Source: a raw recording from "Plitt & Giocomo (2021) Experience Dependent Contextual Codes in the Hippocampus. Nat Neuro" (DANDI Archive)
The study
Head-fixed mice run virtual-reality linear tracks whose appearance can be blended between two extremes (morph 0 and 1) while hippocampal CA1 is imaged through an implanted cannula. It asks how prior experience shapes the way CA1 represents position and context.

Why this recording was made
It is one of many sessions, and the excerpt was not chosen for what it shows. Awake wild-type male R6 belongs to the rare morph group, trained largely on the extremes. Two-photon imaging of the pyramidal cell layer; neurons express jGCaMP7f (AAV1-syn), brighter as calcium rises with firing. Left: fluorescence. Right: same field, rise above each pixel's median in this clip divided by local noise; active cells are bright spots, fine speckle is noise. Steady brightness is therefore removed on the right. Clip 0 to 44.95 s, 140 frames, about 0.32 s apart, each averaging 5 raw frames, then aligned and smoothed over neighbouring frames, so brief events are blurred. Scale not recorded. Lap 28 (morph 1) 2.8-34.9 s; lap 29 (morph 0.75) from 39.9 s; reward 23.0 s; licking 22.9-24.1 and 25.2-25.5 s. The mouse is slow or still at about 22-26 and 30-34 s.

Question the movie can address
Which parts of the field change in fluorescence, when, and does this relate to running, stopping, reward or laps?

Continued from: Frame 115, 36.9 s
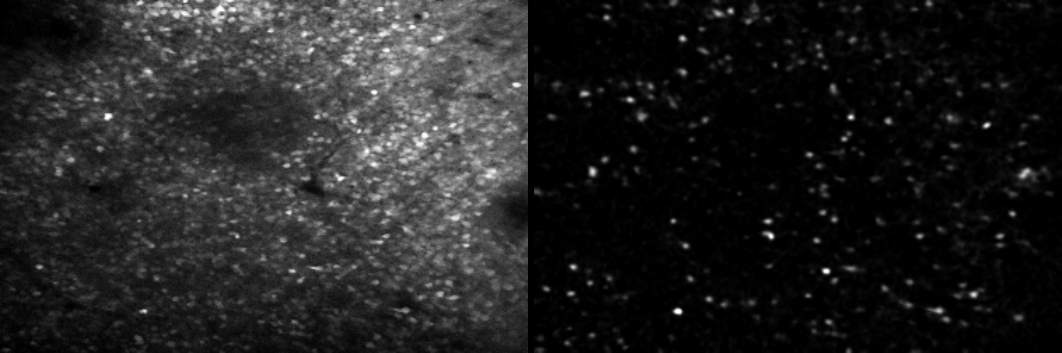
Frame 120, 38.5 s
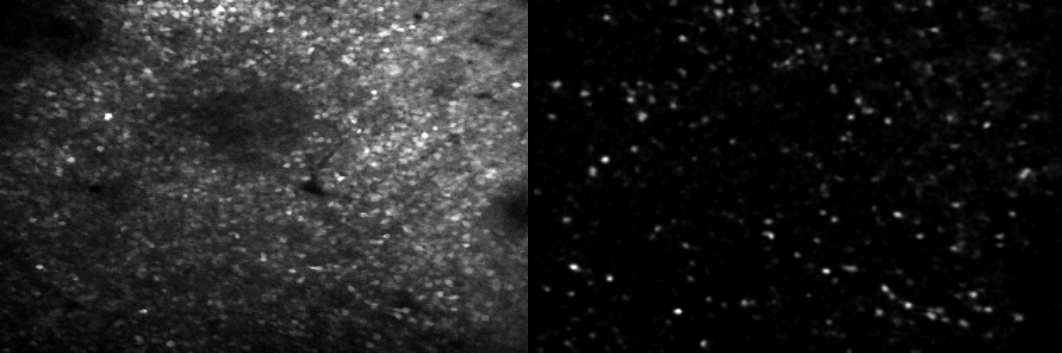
CA1 now calls up again the cells that were active just before lap 28, and does so before the morph 0.75 lap begins at 39.9 s, so that track's appearance on entry cannot be what recruits them. Cells at the lower edge, far left and low right that rose between about 1 and 3 s climb again from 37.2 s, and by 38.2 s the pattern across cells resembles that at about 2 s (correlation near 0.5, far above chance) though these cells were mostly silent in between. The mouse runs at a similar 35-40 cm/s in both gaps, so running, the inter-lap view or time since the last lap could each cue them.

Other recruits join: in the right half, a cell absent at 36.9 s emerges by 37.5 s and is strong by 37.8-38.2 s, and close neighbours higher up follow at 37.8-38.2 s. Lower-central and right-half cells weaken at the same time, yet the brightest low-left cell stays on, probably through continued firing.

The bushy structure's upper ridge is now clearly dimming too. Nearly six seconds after the peak it is not fully cleared, but some somata here fade as slowly, so this does not mark it as glial.

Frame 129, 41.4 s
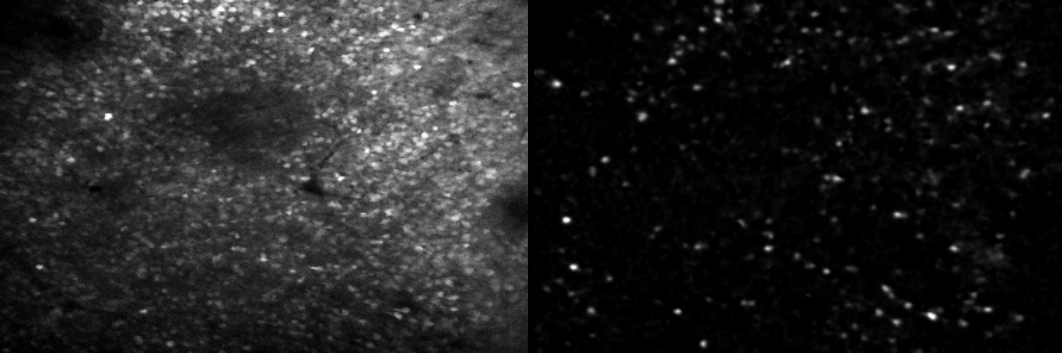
CA1 repeats, around entry to the morph 0.75 track at 39.9 s, much of the sequence it played at the start of the morph 1 lap. The active pattern at 40-41 s matches that at 3.2-3.6 s best (correlation about 0.66), at similar times and track positions relative to lap start. A far-left cell climbs to bright by 39.5 s, low-right and lower-edge cells strengthen, and a right-half cell is strong by 40.7 s and brighter at 41.4 s; all were active at the matching stage of lap 28, and the far-left and right-half cells were silent for most of the interval between. Recurrence after more than 30 s favours track start or the run into it over elapsed time alone, as place cells would show if they treat 0.75 like 1.

The match is not complete. Another right-half cell, clear by 40.4 s and peaking near 40.7 s, barely lit in lap 28, which could reflect the changed appearance or ordinary lap-to-lap variation.

The long-active low-left cell dims, so its drive has probably weakened. The bushy structure leaves only a small remnant of the ridge. A diffuse patch low on the right at 41.4 s occupies the same place as the one seen near 4.9 s, so it too recurs.

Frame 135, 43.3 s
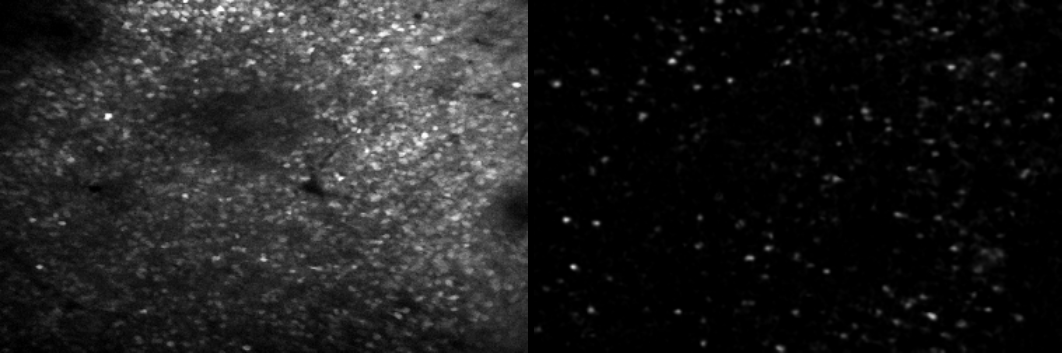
CA1 sheds activity faster than it recruits cells early in the morph 0.75 lap, with no lick, reward or stop, as the mouse slows from about 42 to 20 cm/s. The right-half cells recruited around entry fade gradually, as do a low-right cell and one at the lower edge. This slow decline fits weakening drive plus calcium clearance as the mouse leaves the track's start, but the fine speckle dims too, so a focus or processing effect may exaggerate the shared loss.

Recruitment continues to follow the order of lap 28. The left cell that now brightens beside its fading neighbour is the far-left cell that switched on there at about 4-6 s, and the lower-central riser is the cell that persisted from about 7 s, as the mouse reaches similar track positions. One upper-left cell that emerges by 42.4-42.7 s had no clear counterpart in lap 28, so the overlap is incomplete.

The diffuse low-right patch intensifies until about 42.0 s, near 76 cm, then fades without spreading. In lap 28 the same patch peaked at about 4.5 s, at a similar position, which suggests position-linked input to neuropil or an out-of-focus neuron more than a spontaneous glial event.

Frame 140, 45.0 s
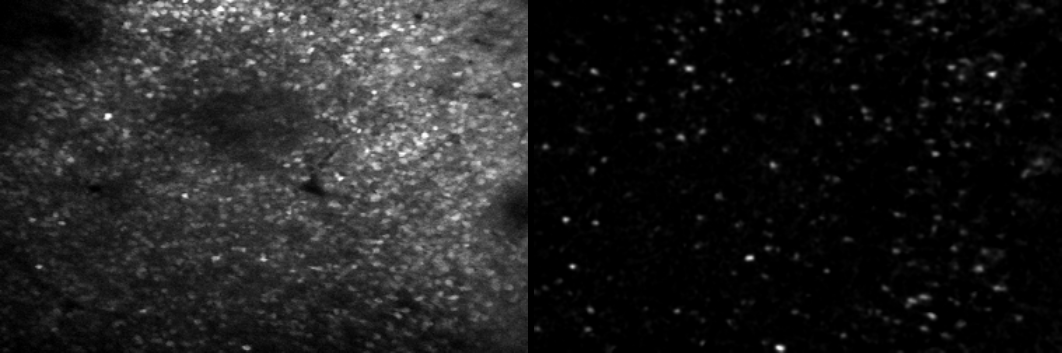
CA1 returns to recruiting cells about five seconds into the morph 0.75 lap, while others decay without a lick, reward or stop. In the upper right, one faint cell climbs from 43.7 s to strong by 44.3 s; it did the same at about 5-6.5 s in lap 28, near the same 140 cm of track. Another just below emerges by 44.0 s and had no such counterpart. Persistent lower-central and lower-edge cells also strengthen, again as in lap 28, whereas several left cells and a low-right cell fade. Peak times of cells shared by the two laps keep nearly the same order, as expected of place cells that carry one map across morphs 1 and 0.75, though with one pair of laps the unmatched cells cannot be called context-coding.

Beside the right-edge dark gap, diffuse calcium builds from 44.0 s just above the short remnant process, within or beside the earlier bushy territory. A fainter rise occurred there at about 7.8 s, at a similar stage of lap 28, so this signal is probably tied to track position or running rather than to stopping, and may not be the same source as the large bushy event. An astrocyte remains possible but unproven. The weaker low-right patch continues to fade.

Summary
CA1 pyramidal neurons turn spatial, sensory and internal inputs into sparse firing, which jGCaMP7f reports as calcium rises. Here most signals take two to five seconds to halve, so they outlast their bursts by far longer than usual. Scattered cells took turns being active while most stayed quiet, and neighbours often rose and fell separately. During the morph 1 lap the active set turned over (2.8-10.7 s), grew (11-16 s), thinned (17-19.4 s) and grew again from about 20 s, before the slowing at 22 s and reward at 23.0 s, to a maximum near 24-26 s. It faded after running resumed and grew again at 30-33 s as the mouse stood at 442 cm. Then the cells active around the start of lap 28 came back, in nearly the same order, around the start of the morph 0.75 lap (37-45 s). Separately, a bushy structure beside the right-edge dark gap gained calcium from about 29 s, peaked near 32.7 s and cleared over seconds. Its source is uncertain.

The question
The movie answers this better than a single lap could. Fluorescence changes in scattered soma-sized spots across the field, in one bushy territory at the right edge, and in a diffuse low-right patch. The clearest link is to laps: 29 of 44 cells active at 2-7 s were active again after 39 s, against about 10 expected by chance, with peak times correlated at 0.94, and the low-right patch recurred too. Cells returned before lap entry (37-39 s), so running or the inter-lap view contributes as well as the track. In a session from another mouse, the starts of two morph 0.75 laps matched (about 0.6) while morph 0 did not match 0.75 (under 0.2), which fits 0.75 being treated like 1 here; this clip has no morph 0 lap to test it. Recruitment was strong near the reward and during the stop at 30-33 s, and the post-reward set faded once running resumed. Reward, position, expectation and immobility overlap there, so their roles cannot be separated.

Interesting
1. The recurring sequence (1-7 s and 37-45 s) suggests a shared map at the start of morph 1 and 0.75 laps, with a few cells in only one lap, such as right-half and upper-left cells at 40.7 and 43 s. I am confident of the recurrence, less so that position rather than running since lap start drives it. Many laps at each morph, with speed matched, would separate these.

2. Cells joined while the mouse stood still at 30-33 s, so passage through place fields did not order them. Place coding during immobility or ripple-related drive could. Slow calcium decay blurs which cells kept firing; I am moderately confident only for those holding a plateau, such as the low-left cell bright from 31 to 37 s. Spike inference from unsmoothed data with field recordings would test this.

3. The bushy event at 29-36 s could be an astrocyte, dendrites, neuropil or a local event caused by syn-driven indicator expression, as reported in CA1, though those waves are larger and travel [PMC11265795]. I am confident that calcium rose, but not of the source: the core led the arbor, and its haze cleared no more slowly than neuronal somata. A glial marker, a depth stack and many events aligned to movement and pupil size would test this.

